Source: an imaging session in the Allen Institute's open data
# A repeated picture slowly sets the activity level of VIP interneurons in visual cortex

VIP interneurons are best known for reporting what an animal is doing: they become active when it runs or is aroused. In this patch of primary visual cortex, in a mouse that ran most of the time, they reported more about what the animal had been seeing for the last few seconds. One photograph, flashed over and over, lifted the local population to a plateau. Another held it close to its resting level. The plateau took about five seconds to build, lasted through the blank gaps between flashes, and lost half its height within a second of the picture being replaced. It appeared whether or not the mouse was working for reward.

## The circuit and the experiment

VIP cells are inhibitory neurons, named for the vasoactive intestinal peptide they make, and are commonest in the upper layers of cortex. Their main targets are somatostatin (SST) interneurons, which inhibit excitatory pyramidal cells. Active VIP cells therefore tend to release pyramidal cells from inhibition (reviewed by Apicella and Marchionni, 2022). SST cells inhibit VIP cells in return, and the two prefer opposite stimuli. Weak, low-contrast patterns favour VIP cells, and strong ones favour SST cells (Millman et al., 2020). The balance between them is thought to set the gain of the local circuit.

This Allen Institute session followed 23 VIP cells, 175 µm deep in layer 2/3, in a 172-day-old female mouse. The cells made the calcium indicator GCaMP6f and were imaged 31 times a second for 75 minutes. Activity is given as the percentage rise in fluorescence above a cell's resting level (ΔF/F), averaged over cells unless stated. Background signal makes this an underestimate, especially in dim cells. Differences are in percentage points, and ± marks a standard error.

The head-fixed mouse was free to run on a disc. For an hour one of eight photographs flashed for 250 ms every 750 ms, with grey in between. Each picture repeated in a series, typically for 9 seconds, until another replaced it. Licking just after a change earned water. On 178 occasions a flash was omitted. Five minutes of grey screen came before and after the task, and a short film closed the session. The mouse had been trained on other pictures and had met these in three earlier sessions. They are named here by their library numbers.

The mouse divided the hour into two useful halves. For 29 minutes it licked eagerly and impulsively. It caught 43 of 69 changes (62%), but also licked at 27% of comparable unchanged flashes and spoiled 326 of 408 trials by licking early. It then all but stopped licking and let 174 changes in a row pass, while continuing to run. It returned to the task for the final minute.

## 1. The picture sets a sustained level

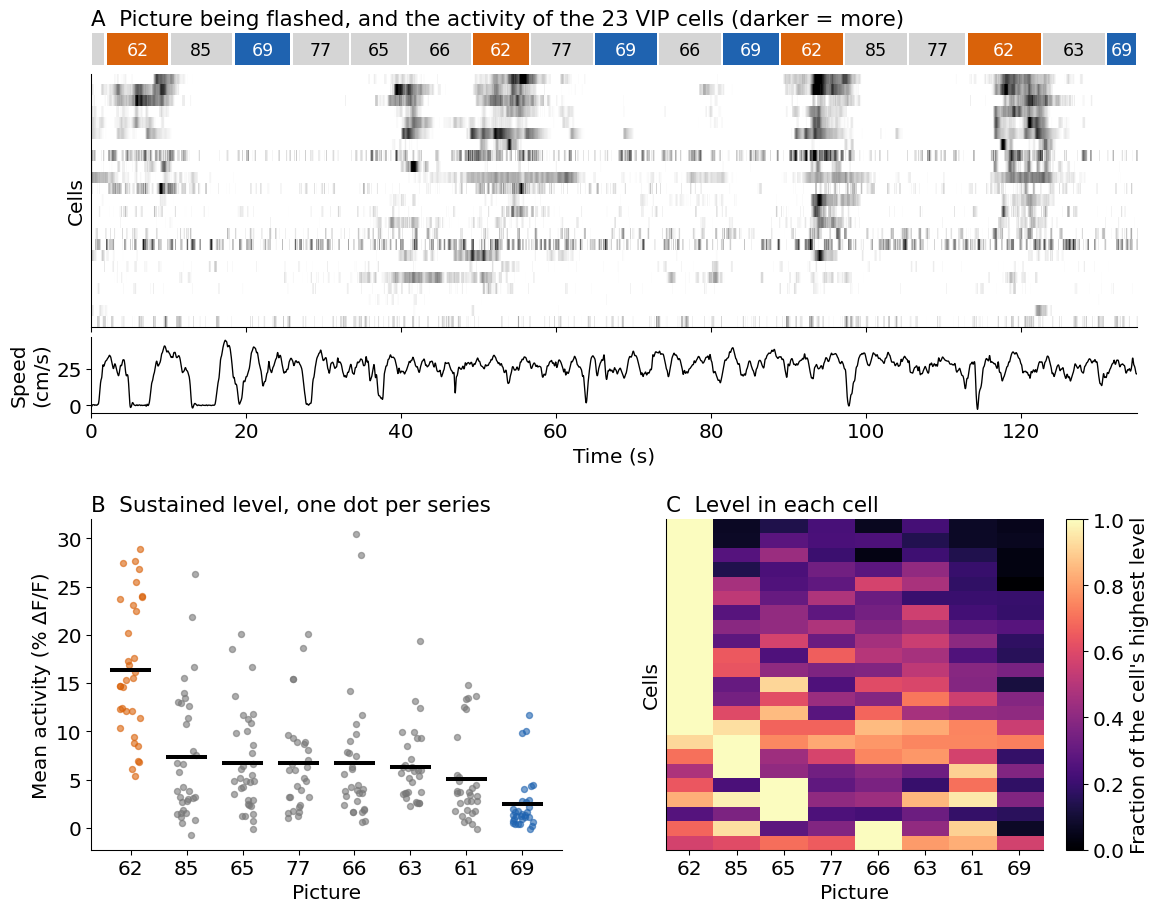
Panel A shows an especially clear stretch from the second half of the hour. The mouse runs through most of it, and the cells switch on together whenever picture 62 comes round. Across all 252 series, activity from the sixth flash onward averaged 16.3 ± 1.2% for picture 62 and 2.5 ± 0.5% for picture 69. The other six pictures lay between 5.1% and 7.3% (panel B). Picture identity accounted for a third of the variation between series, against 3% for shuffled labels.

The cells largely agreed with one another (panel C). The level depended on the picture in 22 of 23 cells, and all 23 were more active with picture 62 than with picture 69, although six supplied three quarters of the difference. Picture 62 was the best for 15 cells and picture 69 the worst for 20. Yet the cells were not copies of each other. The six middling pictures gave indistinguishable average levels, but the pattern across cells identified which one was showing in 63% of held-out series, where chance is 17%.

That identification used only the grey gaps, when no picture was on the screen. With picture 62 the population rippled by only 1.3 points over each flash cycle. Sixteen cells did follow the flashes, one by as much as 12 points, but they peaked at different moments and partly cancelled. The indicator smooths fast changes, but it was not simply carrying flash responses into the gaps. About 69% of the inferred calcium entry arose in the gaps, which fill two thirds of the time.

Running speed, pupil size, gaze and brain movement barely differed between pictures. Allowing for all of them, and for licking and slow drift, left the effect intact. So did leaving out the most active cell.

The likeliest source is the content of the pictures at the spot in the visual field that this patch serves. Picture 62 may place weak contrast there, favouring VIP cells, while picture 69 may place strong structure there and recruit SST cells. This is a guess, since neither the pictures nor the receptive fields were available. It predicts that a distant patch of cortex would favour a different picture.

## 2. The plateau builds slowly and collapses quickly

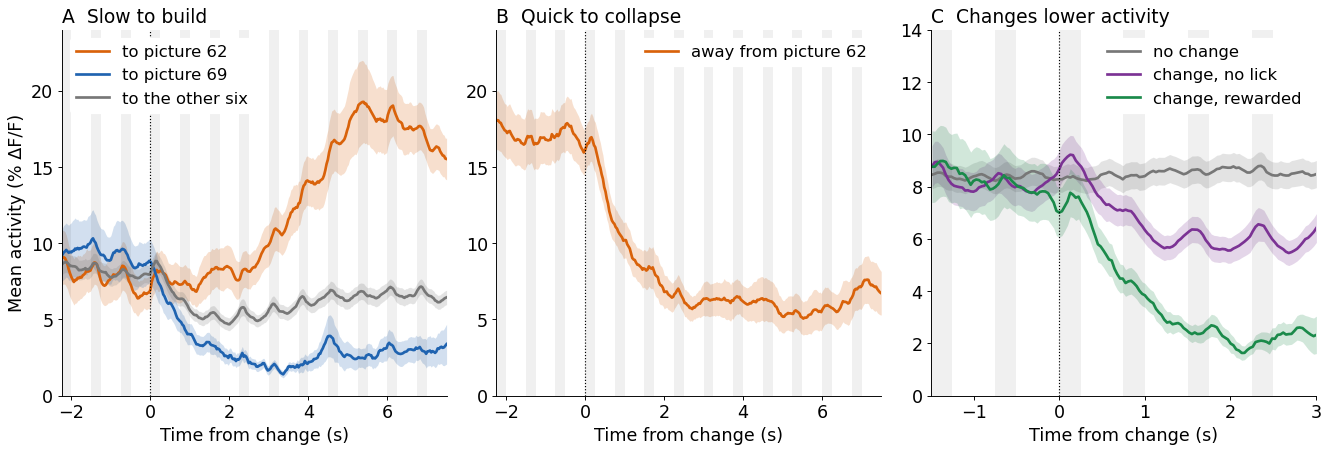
The best picture did little when it first appeared (panel A; grey stripes mark flashes). Activity averaged 7.7% over its first two flashes and 17.5% over the seventh to ninth, rising in 29 of 32 series. The climb was half complete at 3.8 seconds (95% interval 3.2 to 4.5). Once reached, the level barely faded. It was still about 16% between the 21st and 40th flashes in the eight series that ran so long. When another picture took over, the fall was half complete in 0.7 seconds (0.5 to 1.1; panel B). Picture 69 pulled activity down just as quickly.

A mouse resuming its run after a drink could mimic such a climb. But the climb occurred in all eight series through which the mouse ran without a pause, and it was at least as clear after licking had ceased. Omitted flashes did not cause it, since series without them reached halfway at 3.5 seconds. Calcium accumulation and a nonlinear indicator could exaggerate the contrast between rise and fall. They do not impose a delay of seconds, however, because the same population rose by 50 points within 0.4 seconds when the film began.

Other work offers a mechanism. During ten seconds of high-contrast stimulation, VIP cells in this area grow more active while most SST cells adapt and weaken (Heintz et al., 2022). Repeating a picture may likewise wear down the inhibition that it recruits. A new picture would engage fresh inputs and restore that inhibition at once. No SST cells were recorded here, so this remains an interpretation.

## 3. Activity falls after a change, and further during drinking

The event that the mouse was trained to detect produced little excitation. A changed picture added about half a point to the immediate flash response. The main effect came afterwards and had the opposite sign (panel C above). Over all 251 changes, activity fell from 8.1% just before to 5.3% between 1 and 2.5 seconds later. Seventeen cells fell significantly and none rose. Sham changes, in which the same picture continued, left activity flat.

Part of the fall needed no response from the animal. On 146 changes without licking or a nearby omission, activity dropped from 8.2% to 6.0% while running speed held steady. About 60% of this was simply the collapse of the picture 62 plateau. With both extreme pictures excluded and running unbroken, the drop was about a fifth and no longer statistically secure (39 changes, p = 0.09).

Rewarded changes brought a deeper fall, from 8.2% to 2.5%. Only two cells rose significantly, while 14 fell. The mouse halted to drink, but halting did not seem to be enough. In 24 similarly sharp stops without a change or reward, activity stayed level over the same interval. Brief unrewarded licks, however, were followed by a dip of about 2 points, so the water itself cannot be singled out.

This differs from the cortex-wide activation of VIP cells by reward found in mice learning an auditory task (Szadai et al., 2022). One possible reason is that water had long ceased to be news to this trained mouse. Another is that inhibition from the new picture combines with a change of state during licking. Licking also moved the brain slightly, so the exact depth of the rewarded fall is uncertain.

## 4. Missing flashes release a ramp of very uneven size

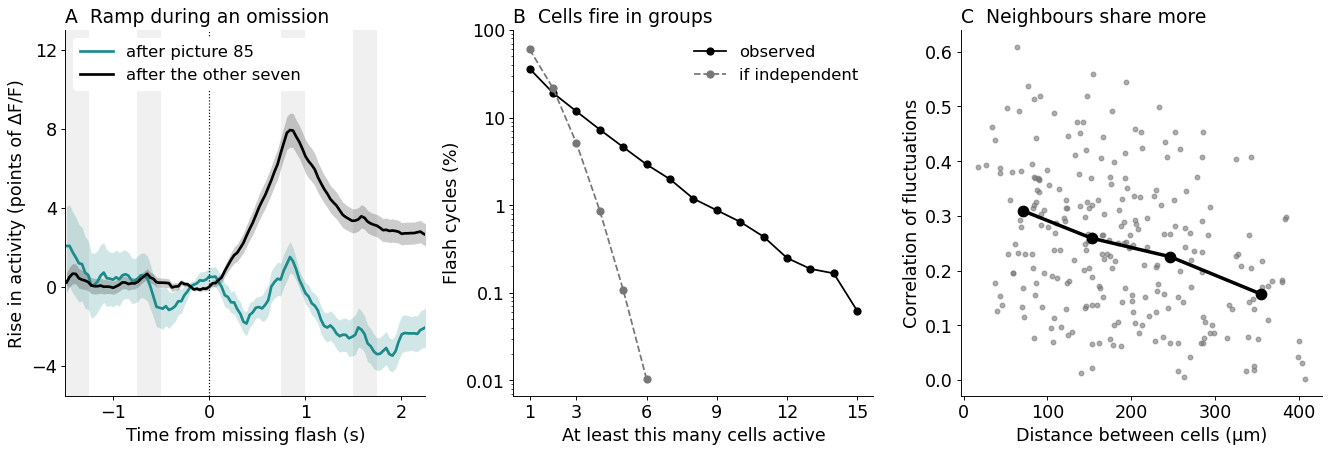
In this task, novel pictures are known to drive VIP cells directly. Familiar pictures suppress them, and their activity ramps up when a flash is omitted (Garrett et al., 2020). By this fourth session with the new pictures, the population behaved largely in the familiar way. Omissions raised activity by 5.9 ± 0.7 points, against 0.3 for an ordinary flash, and 21 of 23 cells took part. The ramp peaked about 90 ms after the next picture appeared and then fell most of the way back with a time constant of 0.36 seconds (panel A). The familiar pattern was incomplete, though. Only four cells climbed reliably through the ordinary gaps, and at least eight gave a small rise after the flash of some picture.

The smooth average hides very uneven single events. Activity rose in 82% of omissions, against half of ordinary flashes, but only 26% went beyond the range that held 95% of ordinary flashes. The largest fifth supplied two thirds of the summed response. Ramp size was unrelated to the time since the last omission and to how long the picture had been repeating. It grew modestly with running speed (rank correlation 0.2).

The preceding picture may matter too. After picture 85, activity first sagged and then recovered late, for a net rise of 0.6 ± 0.8 points. The other seven gave between 4 and 10 points, averaging 6.8 ± 0.8. The difference is tentative, because picture 85 was singled out after the fact, and the overall picture effect was borderline when each series counted only once.

The VIP omission response has been described as unspecific to the stimulus (Najafi et al., 2025). Electrical recordings, however, suggest that such ramps are an after-effect of the preceding picture and not a response to its absence (Nitzan and Buzsáki, 2025). Inhibition left by the last flash would wear off, and the next flash would restore it. The results here fit that view but cannot exclude a timed expectation, because the gap never varied in any other way.

## 5. Running helps, and giving up the task changes little

The classic effect of locomotion was present. Activity averaged 8.2% during brisk running and 2.5% during stillness, and the difference had the same sign in all 23 cells. But this mouse was moving 90% of the time, and speed explained little from moment to moment. On held-out stretches of the task, running predicted 4% of the variation in population activity and pupil size predicted none. The picture and its repeat count predicted 15%. Together with omissions they all reached only 21%. A mouse that rested more would probably shift these shares towards running.

Picture and running acted together. Picture 62 gave 17% during brisk running and 10.4% in the six series in which the mouse paused, or about 8% once a pause had lasted two seconds. The middling pictures gave 7.5% during running and 1.8% during pauses. Picture 69 held activity to 2.4% even at a brisk run. The picture thus mattered in both states, but the plateau was highest during running.

Abandoning the task left the population averages in place. Picture 62 gave 15.2% while the mouse was licking and 16.8% after it quit. The mean omission ramp was 6.2 and 5.8 points, although the median went from 1.7 to 4.1, an uncertain change. The mouse had not become drowsy, for it ran slightly faster and its pupil was 10% wider. These cells appear to depend on movement more than on pursuing reward. Single cells were less constant, ranging from under half to double their earlier activity, partly in step with their resting brightness, which suggests drifting focus. Because the mouse quit only once, loss of motivation cannot be separated from the passage of time.

## 6. Bursts are shared across the patch, most strongly by neighbours

Sharp calcium events, probably bursts of spikes, rode on top of the sustained level. The median cell produced two detectable events a minute during the task, with a range from 0.2 to 33, and one bright cell supplied half of the summed event size. These are not firing rates, since single spikes and steady firing would mostly be missed. Even in stretches without a detected event, cells averaged 7.9% with picture 62 and 1.3% with picture 69.

Events tended to come together (panel B above). No cell had one in 64% of flash cycles, compared with 40% expected of independent cells. Six or more were active in 2.9% of cycles, and the largest group held 18. Independent cells would give 0.01%, or 0.5% allowing for shared responses to pictures, omissions and running. These large groups typically spanned 360 µm, most of the imaged patch, and were barely more compact than chance.

Neighbours nonetheless shared more. Fluctuations left unexplained by pictures, behaviour, brain movement and drift were correlated between cells at 0.25 on average. The correlation fell from 0.31 for pairs within 100 µm to 0.16 for pairs more than 300 µm apart (panel C; p < 0.001 against shuffled positions). Stray fluorescence from surrounding processes is an unlikely cause, as that signal was subtracted in full and the gradient held among the clearest cells. The pattern of pairwise correlations matched between the two halves of the hour (r = 0.81) and carried over to the grey screen afterwards (r = 0.66). Similarity of picture preference showed no reliable dependence on distance.

VIP cells are known to be electrically coupled and to draw input from nearby pyramidal cells (Apicella and Marchionni, 2022). Either could bind neighbours on top of a drive shared across the whole patch. If so, pyramidal cells would be released from inhibition in brief episodes at least a few hundred micrometres wide.

## 7. The start of a film far outdoes the task

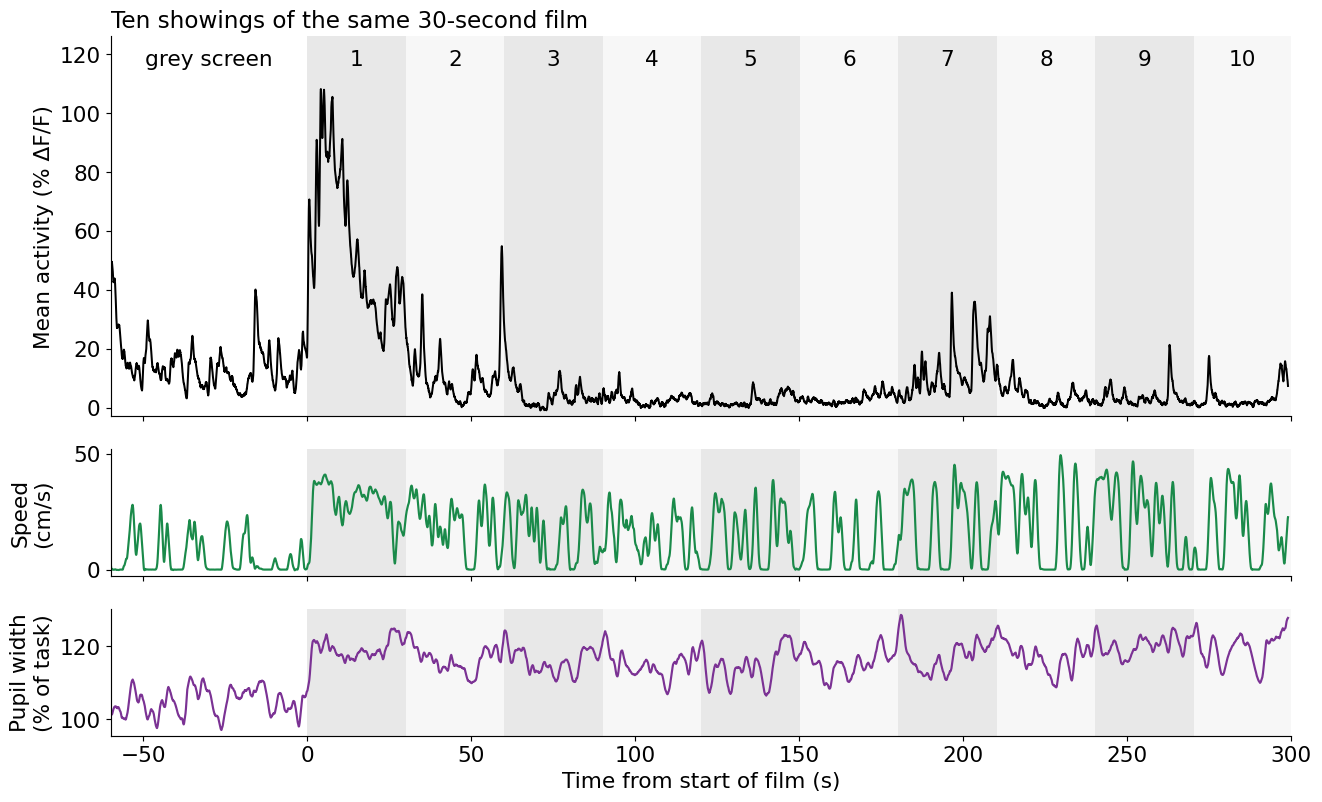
After five minutes of grey screen, a 30-second film played ten times without a break. The first showing raised mean activity to 55%, seven times the task average, with a peak near 100%. The second showing gave 11%, and the remaining eight averaged 4.4%, including a brief resurgence in the seventh. Twenty-one of the 23 cells were most active during the first showing.

The frames were identical each time, so their content alone cannot explain the burst. The mouse did break into a run and its pupil widened. But the pupil was just as wide in the ninth showing, and during fast running activity was 56% in the first showing and 3% in the ninth.

This was a single event, and its cause is a guess. An abrupt change of context may release a neuromodulator such as acetylcholine, whose effect fades within a minute. Visual inputs rested by the grey screen may contribute, and so may dimming. Stray screen light and the persistently wide pupil both suggest that the film was darker than the grey. A still higher peak followed the end of the film, when the screen apparently went dark.

## What this patch of cortex suggests

In this one mouse, VIP cells combined influences on three time scales. A missing flash released them within a second. A favoured picture lifted them to a plateau over about five seconds. The switch to a film drove them hard for tens of seconds. The everyday picture change, despite being the rewarded event, on average turned them down.

The session does not settle whether picture 62 excites the cells or merely fails to suppress them. The grey screen after the task gave 14.5%, close to the plateau, which suggests that the other pictures suppress. The grey screen before the task gave only 6.5%, which suggests excitation, and drifting focus clouds the comparison.

Either way, if these cells act on SST cells as they do elsewhere, the inhibition reaching nearby pyramidal cells depends on which picture has been repeating and for how long. Each change would then arrive in a circuit whose gain had been set by the picture before it. Recording SST and pyramidal cells in the same patch would test that idea.

